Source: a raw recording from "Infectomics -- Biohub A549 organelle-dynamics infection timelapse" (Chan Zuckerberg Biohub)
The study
The archive films live A549 human lung adenocarcinoma cells carrying fluorescent reporters, with and without virus, by light-sheet fluorescence and label-free imaging on the Mantis microscope. With this marker there are 16 Zika fields (well B2) and 4 uninfected control fields (well A2).

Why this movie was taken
It is one of many recordings made to follow organelles during infection, not chosen for what it shows. Zika virus was used at MOI 5. Left: fluorescence, green = SEC61B (endoplasmic reticulum), magenta = pAL17 (viral infection reporter). The archive labels the well G3BP1; SEC61B is inferred from the plate name and signal pattern. From general knowledge, not the record, such flavivirus sensors are anchored in the ER and move into the nucleus once the viral protease cuts them. Right: phase, same field, one plane. 67 frames, 30 min apart, 3 to 36 h after infection (archive's 'hours post perturbation' taken as the first frame); 0.227 µm per pixel. Fluorescence is a projection that may miss part of the cell depth, with fixed contrast and gamma 0.7; bright parts can saturate. Bleaching, drift and focus are uncorrected. Fields of one well can overlap.

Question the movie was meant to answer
Do the ER marker, the infection reporter and cell shape change over this period, and if so when and in which cells?

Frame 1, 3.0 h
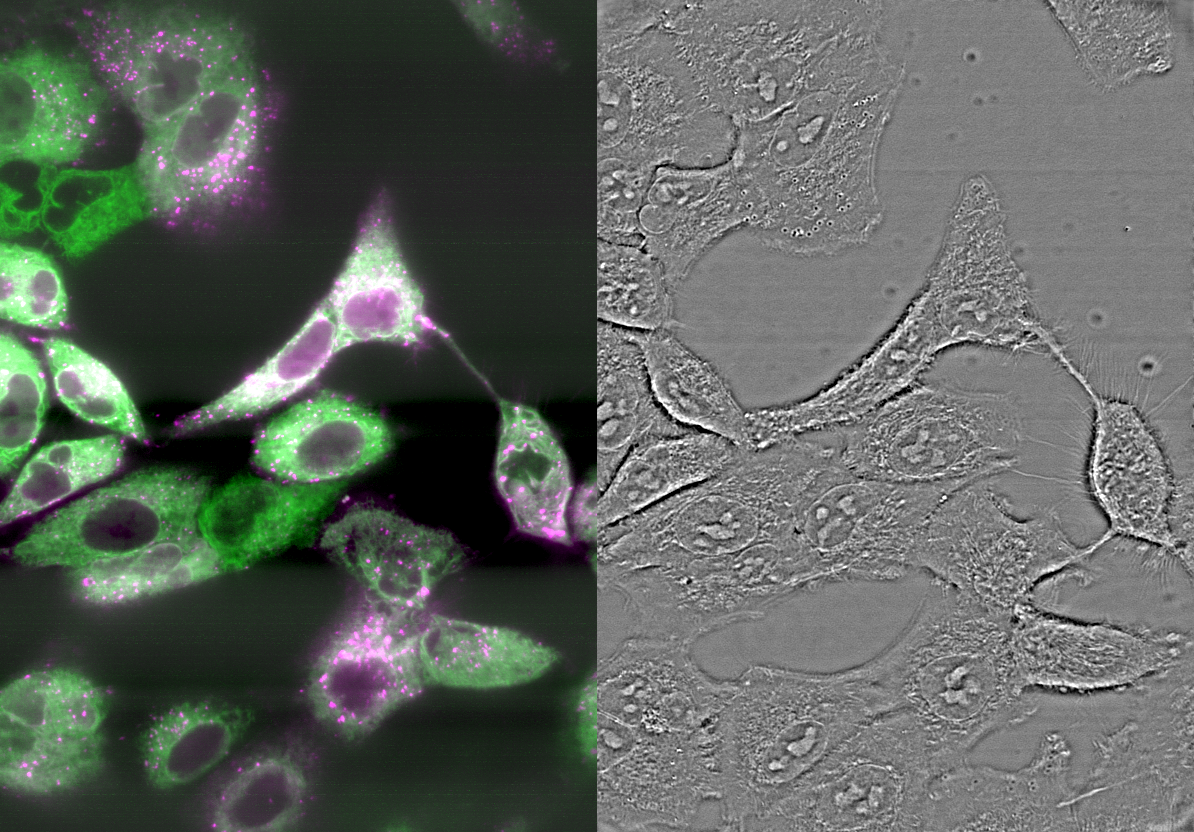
These A549 lung epithelial cells carry SEC61B, a subunit of the ER translocon that marks the membrane network Zika virus will need. In flavivirus infection generally, the incoming RNA is translated at the ER, the NS2B-NS3 protease cuts the viral polyprotein, and the membrane is remodelled into replication sites, often gathered beside the nucleus (PMC10754076). The pAL17 sensor probably sits on the same membrane until that protease releases a fragment into the nucleus, so its relocation would report viral protein activity rather than viral entry.

At 3 h the ER still looks ordinary: SEC61B extends through the cytoplasm, resolves into a fine network in the thinnest cells and outlines many nuclei, with no clear perinuclear mass. Reporter level varies widely between cells. Most nuclei are dim relative to their cytoplasm, but two adjoining elongated cells already have clear nuclear signal. A comparable sensor began to relocate only about 8 h after dengue infection (PMC9640912), so this is more likely high expression or background cleavage than infection, though one frame cannot decide. The reporter also forms cytoplasmic puncta, perhaps lysosomes or aggregates. Phase shows mostly spread, attached cells with distinct nucleoli. One narrower cell has drawn in on retraction fibres and a thin link to a neighbour; its ER surrounds an irregular clear centre instead of a smooth nucleus, and it shows no nucleoli, so it is probably entering mitosis. No cell shows clear viral damage yet.

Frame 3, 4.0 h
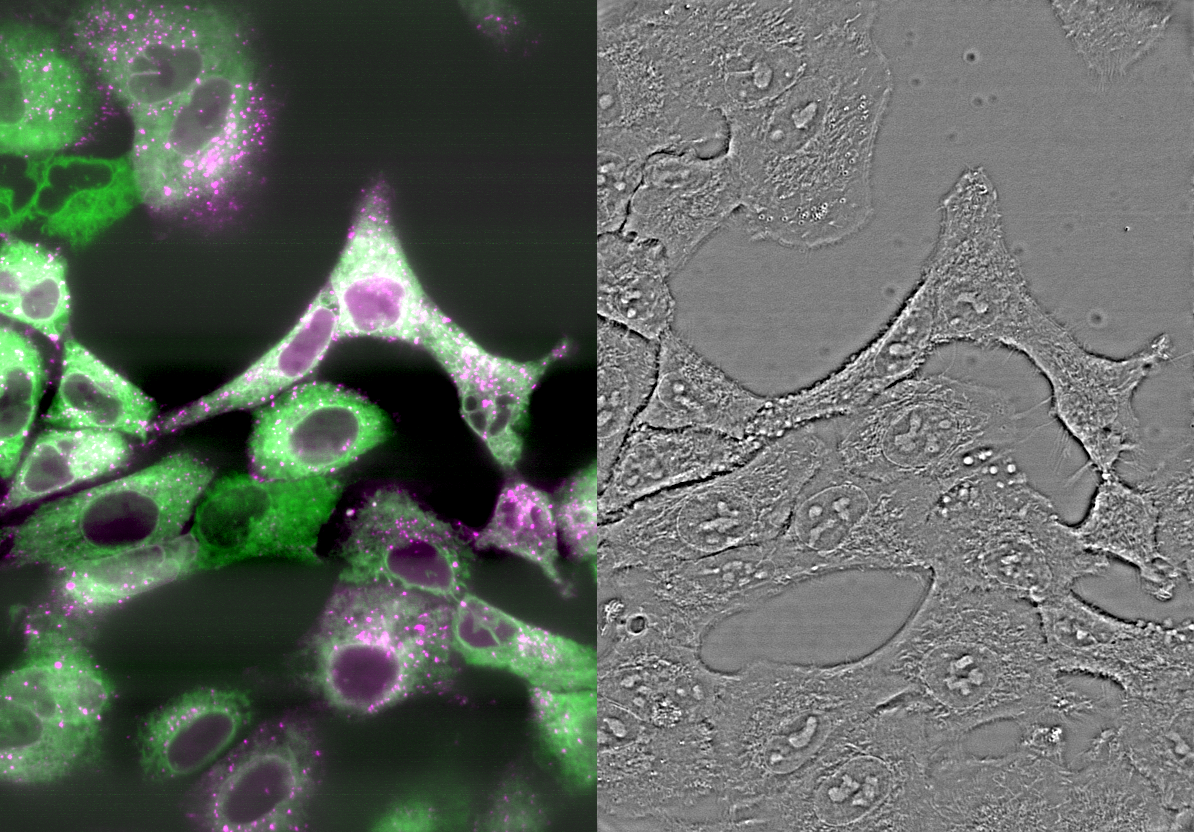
The cells are still running their ordinary cycle at this early stage, and one appears to have divided. The compact cell with retraction fibres, whose ER surrounded an irregular clear centre at 3 h, rounded up further. Two cells now occupy that region, joined end to end, and the upper one has spread along the former thin link toward the elongated pair. Its small, lobed, ER-bounded nuclear compartments fit an envelope re-forming around separated chromosomes, although separation itself fell between frames.

Below them, a cell whose ER was a loose network over an indistinct nucleus now has a smooth, larger nucleus, and its spindle-shaped neighbour has flattened, perhaps as both settle into G1.

The original two reporter-positive nuclei remain much as before, again favouring pre-existing signal. No cell shows convincing new reporter relocation, and the ER shows no viral-type perinuclear mass.

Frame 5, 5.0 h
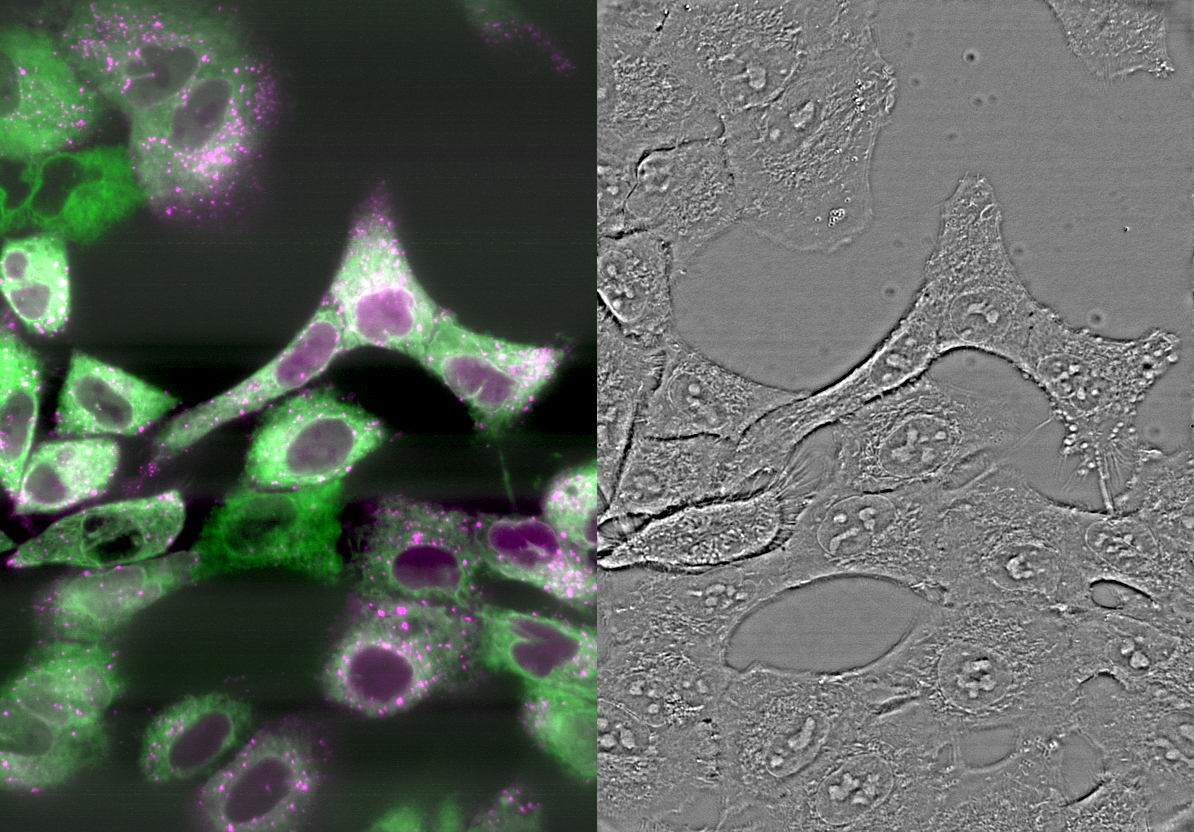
The two presumed sister cells are rebuilding their nuclei in step, which strengthens the division reading. Each went from several ER-bounded compartments to a single larger nucleus with a deep cleft, as expected when the re-formed envelope expands around decondensing chromatin. A thin SEC61B-containing thread still joins them as they spread apart, probably a late cytokinetic bridge. pAL17 signal also became clearer inside both nuclei as they formed. That probably reflects re-import of cleaved or background reporter dispersed during mitosis, so it is weak evidence for new viral protease activity. A folded nucleus in a cell below them has enlarged similarly, suggesting another recent division.

Meanwhile, a flat cell at the other side of the field has begun mitosis, probably reaching prometaphase. Within the last half hour it contracted, leaving retraction fibres, lost its distinct nucleoli, and its smooth nuclear outline gave way to ER around an irregular clear centre.

Elsewhere the ER forms no viral-type perinuclear mass, and non-dividing cells show no convincing reporter relocation.

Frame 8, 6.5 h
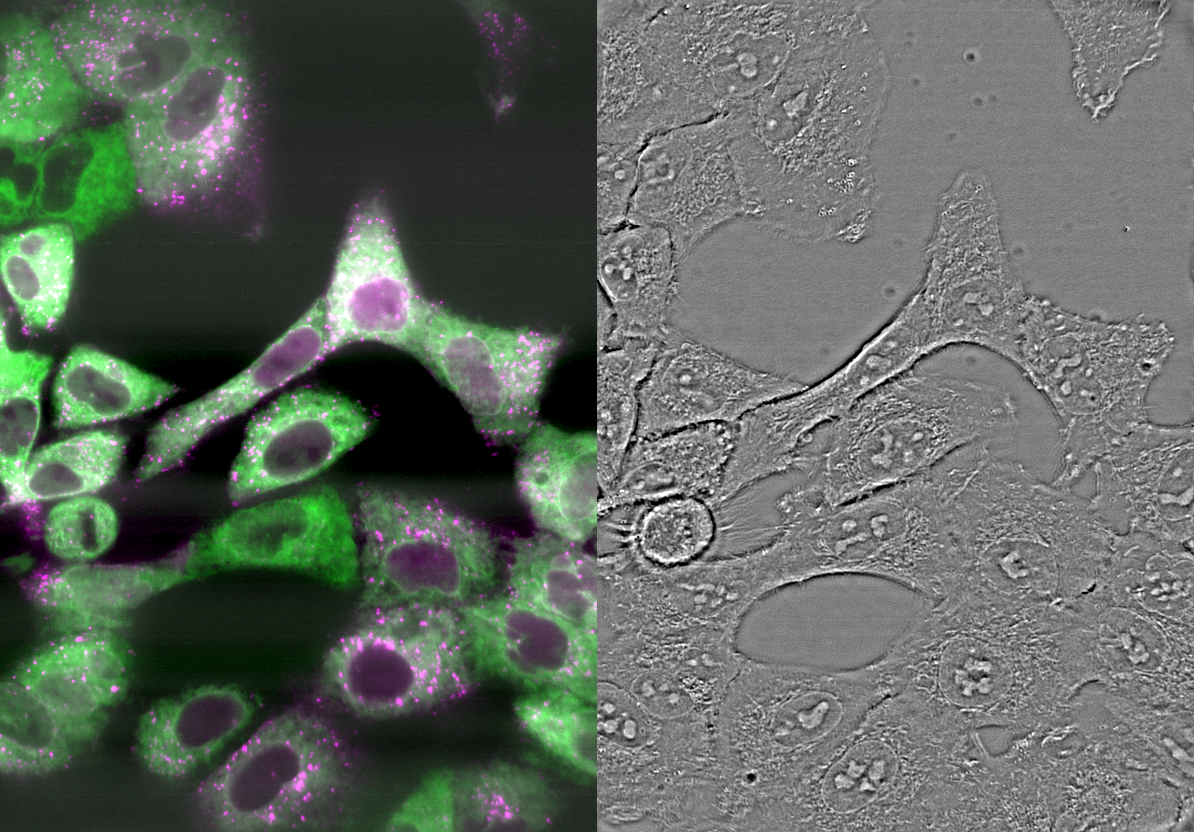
The dividing flat cell has moved from prometaphase into metaphase and is being held there. By 5.5 h it had rounded up on its retraction fibres, and its SEC61B-marked ER now surrounds a straight, bar-shaped clear zone, as expected where the aligned chromosome plate excludes membrane. The bar persists to 6.5 h with no visible separation. An hour is somewhat long for metaphase, so the spindle checkpoint may still be unsatisfied; illumination stress or infection could contribute, but one cell cannot tell.

The two presumed sisters have gone the other way, into G1. The SEC61B thread between them shortened to a remnant and then disappeared, consistent with abscission, and their deeply cleft nuclei became smoother. Their nuclei stand out less in pAL17, but the nuclear signal itself has not fallen; ER signal over the spreading, thinning nuclei has risen instead. The reporter that entered them after mitosis is therefore still there, and it gives no clear evidence for or against protease cleavage.

The elongated pair keeps its nuclear signal, and no non-dividing cell shows sustained new relocation or a viral-type ER mass.

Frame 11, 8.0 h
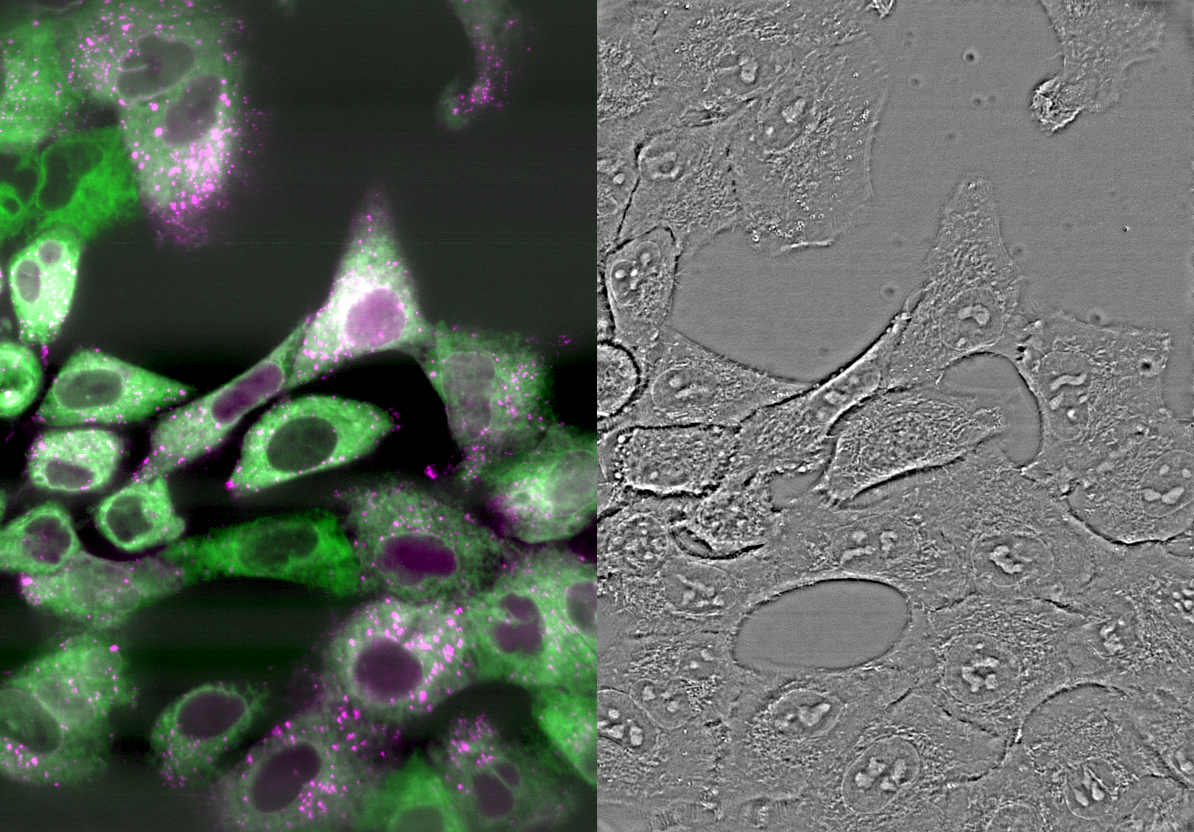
The held metaphase cell satisfied its checkpoint and divided, so the delay was temporary and is weak evidence of viral or light damage. By 7.0 h it had elongated and the bar-shaped clear zone was gone, fitting anaphase or telophase. By 7.5 h there were two compact daughters with irregular, ER-bounded clear centres. By 8.0 h SEC61B outlines a larger nucleus in each as the envelope expands, and the daughters are starting to respread.

A neighbour at the field edge has entered mitosis meanwhile. It rounded up, and its smooth nuclear outline gave way to ER around an irregular clear centre, probably prometaphase.

In the large flat cell at the opposite margin of the gap, pAL17 puncta became brighter and more clustered as its protruding corner pulled in. That probably reflects vesicle crowding or aggregation, not sensor cleavage, because its nuclei stay dim. In the upper reporter-positive cell, both markers concentrate beside the nucleus; thicker cytoplasm could explain this, so it is not yet a viral ER mass. No non-dividing cell shows convincing new nuclear relocation.

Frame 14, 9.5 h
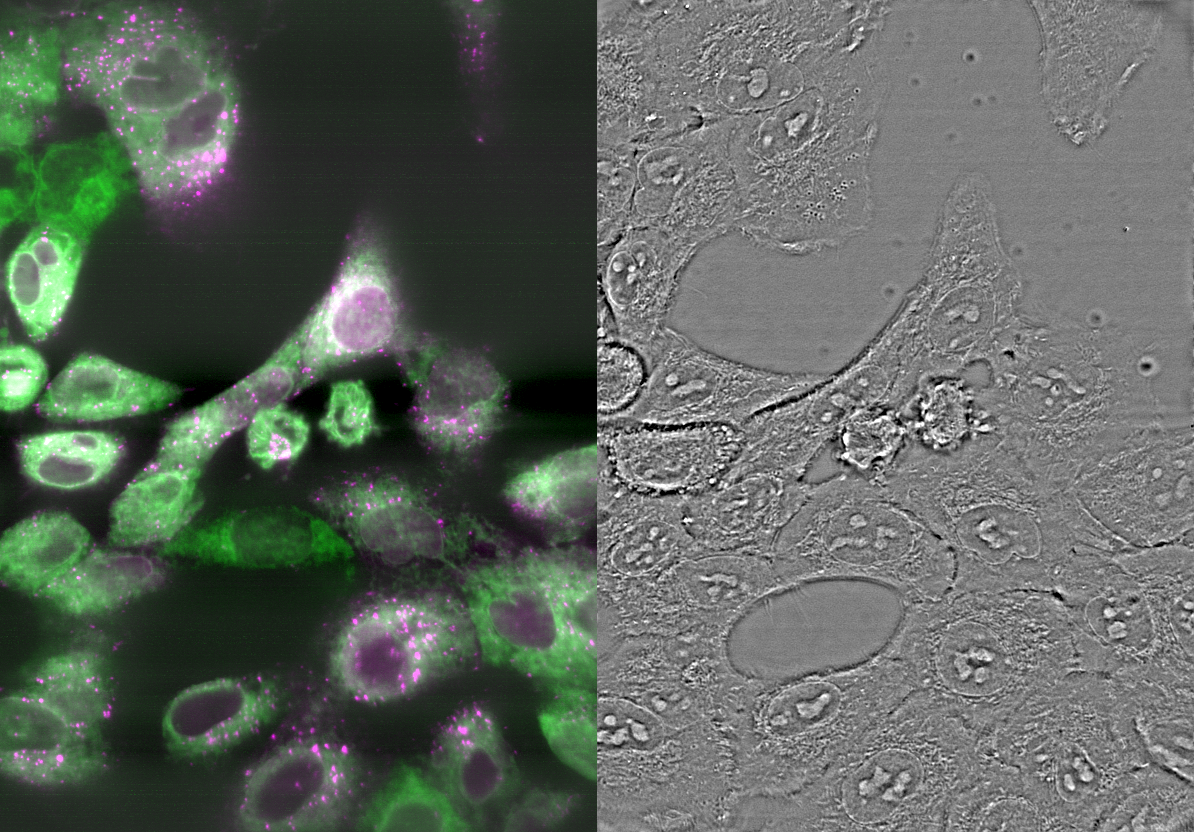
Another cell has passed through mitosis without an obvious delay. The spindle-shaped cell below the elongated reporter-positive pair still had a smooth nucleus at 8.0 h. By 8.5 h it was round, with SEC61B-marked ER in curved sheets around an irregular chromosome space, and by 9.5 h it was two compact daughters. Their rough, blebbed surfaces probably reflect cortical contractility during cytokinesis; apoptosis is less likely given the paired cells and organised ER, but respreading would settle it. One daughter holds most of the visible pAL17 puncta, suggesting uneven inheritance rather than new cleavage.

The edge cell is slower: its ER now surrounds a bar-shaped clear zone, fitting metaphase, and it has not visibly divided. The earlier daughters are respreading around enlarging nuclei.

In the lower cell of the elongated pair, nuclear pAL17 has become less distinct, as has that of a flat cell nearby, where ER signal now overlies the nucleus. Flattening or focus could explain both, and neither suggests rising protease activity. The upper cell's perinuclear concentration persists but remains ambiguous.

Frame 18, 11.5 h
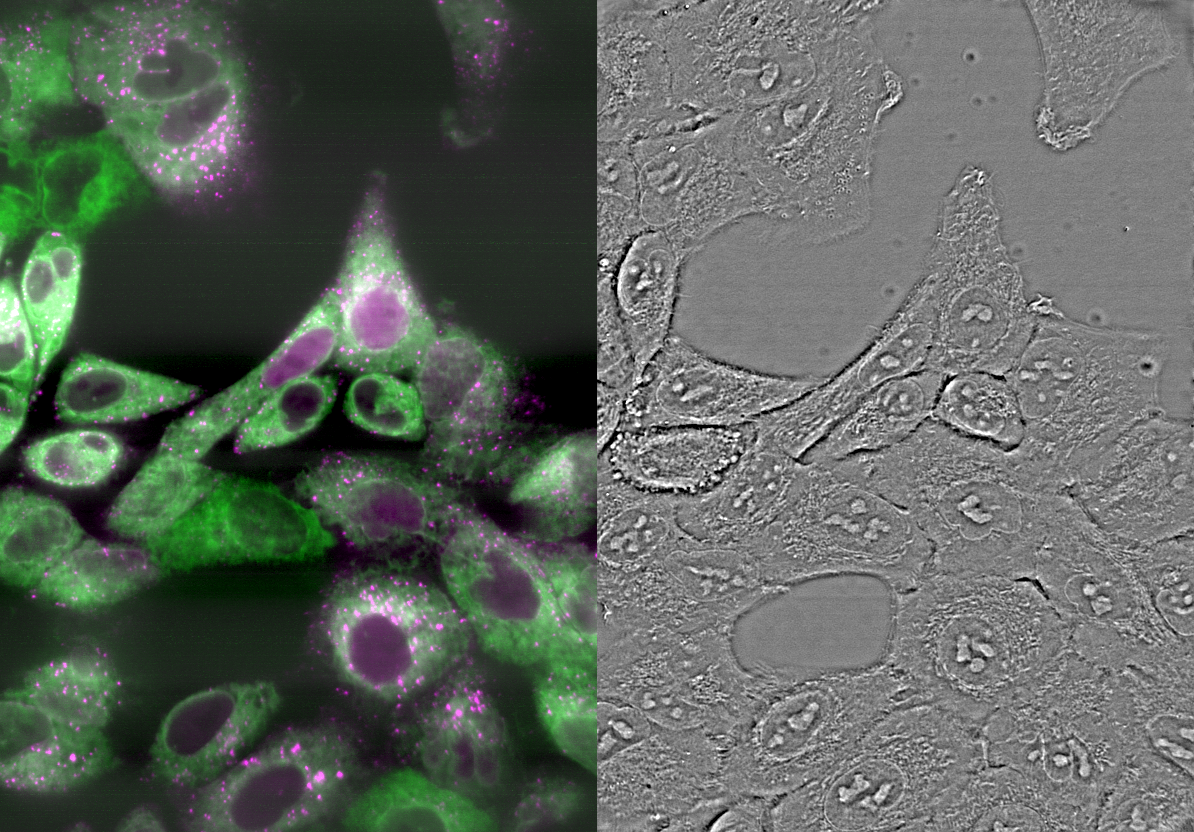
The two blebbing daughters were completing division, not dying: by 10.0 h their surfaces were smooth and SEC61B enclosed re-forming nuclei, and by 11.5 h they had respread with nucleoli visible in phase. One nucleus keeps a deep ER-lined fold, probably left from envelope reassembly. The edge cell also left metaphase; by 10.5 h two cells with ER-bounded nuclei lay in its place, so both mitoses ended successfully.

The lower cell of the elongated pair regained a distinct pAL17-positive nucleus, mostly between 10.5 and 11.0 h, and a flat cell nearby did so more weakly. Neither cell divided, so reporter re-import after mitosis cannot explain this. Protease cleavage is possible, but ER signal overlying these nuclei cleared at the same time, as it did over a spindle-shaped cell's nucleus without comparable pAL17 gain. A depth or focus change may therefore have unmasked existing reporter. The upper cell's nucleus also stands out more, while its perinuclear concentration has softened, weakening the viral ER-mass reading.

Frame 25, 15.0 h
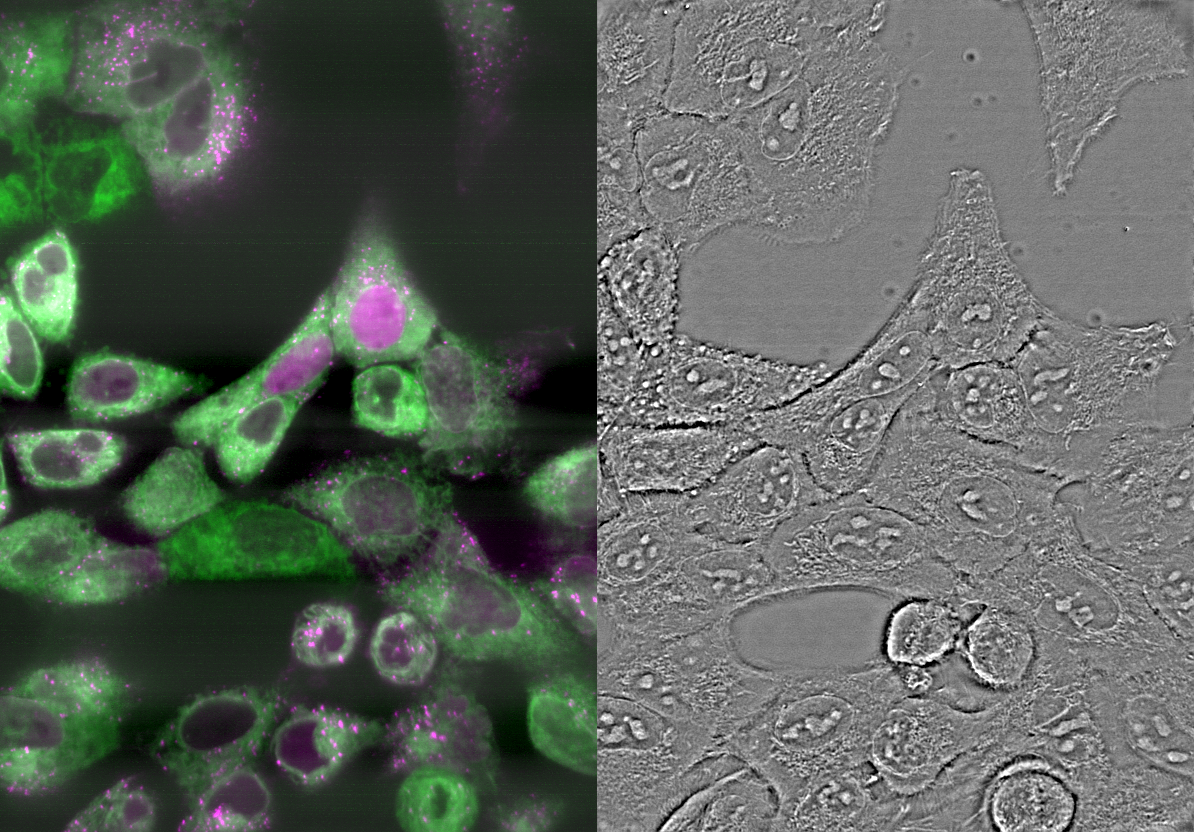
Most of the change here is again cell division, so by 15 h infection has not visibly halted the cycle. The broad cell beside the small gap, still flat with an intact nucleus at 13.0 h, is round by 14.0 h, elongates with two separate chromosome spaces at 14.5 h (late anaphase or telophase), and is two round daughters by 15.0 h. Its moderate nuclear pAL17 signal did not prevent a prompt mitosis, and both daughters inherited puncta. A cell below had started earlier, its envelope giving way at 12.5 h and its daughters separate by 14.0 h. At 15.0 h one of them gathers SEC61B-marked ER against one side of a pAL17-positive nucleus. This may be the start of viral remodelling, but ER crowding and reporter re-import just after mitosis could look the same. A third, SEC61B-rich cell has remained round since 14.0 h.

In the elongated pair, which has not divided, nuclear pAL17 persists, and the upper nucleus stands out more as its cytoplasmic signal falls. That fits slow sensor cleavage, though focus may contribute. The flat neighbour's nuclear signal only fluctuates. Cells along the large gap put out rounded, phase-bright surface blebs in bouts from about 13 h; SEC61B-containing blebs on the edge cell show these are cortical protrusions, a sign of contractility rather than storage granules.

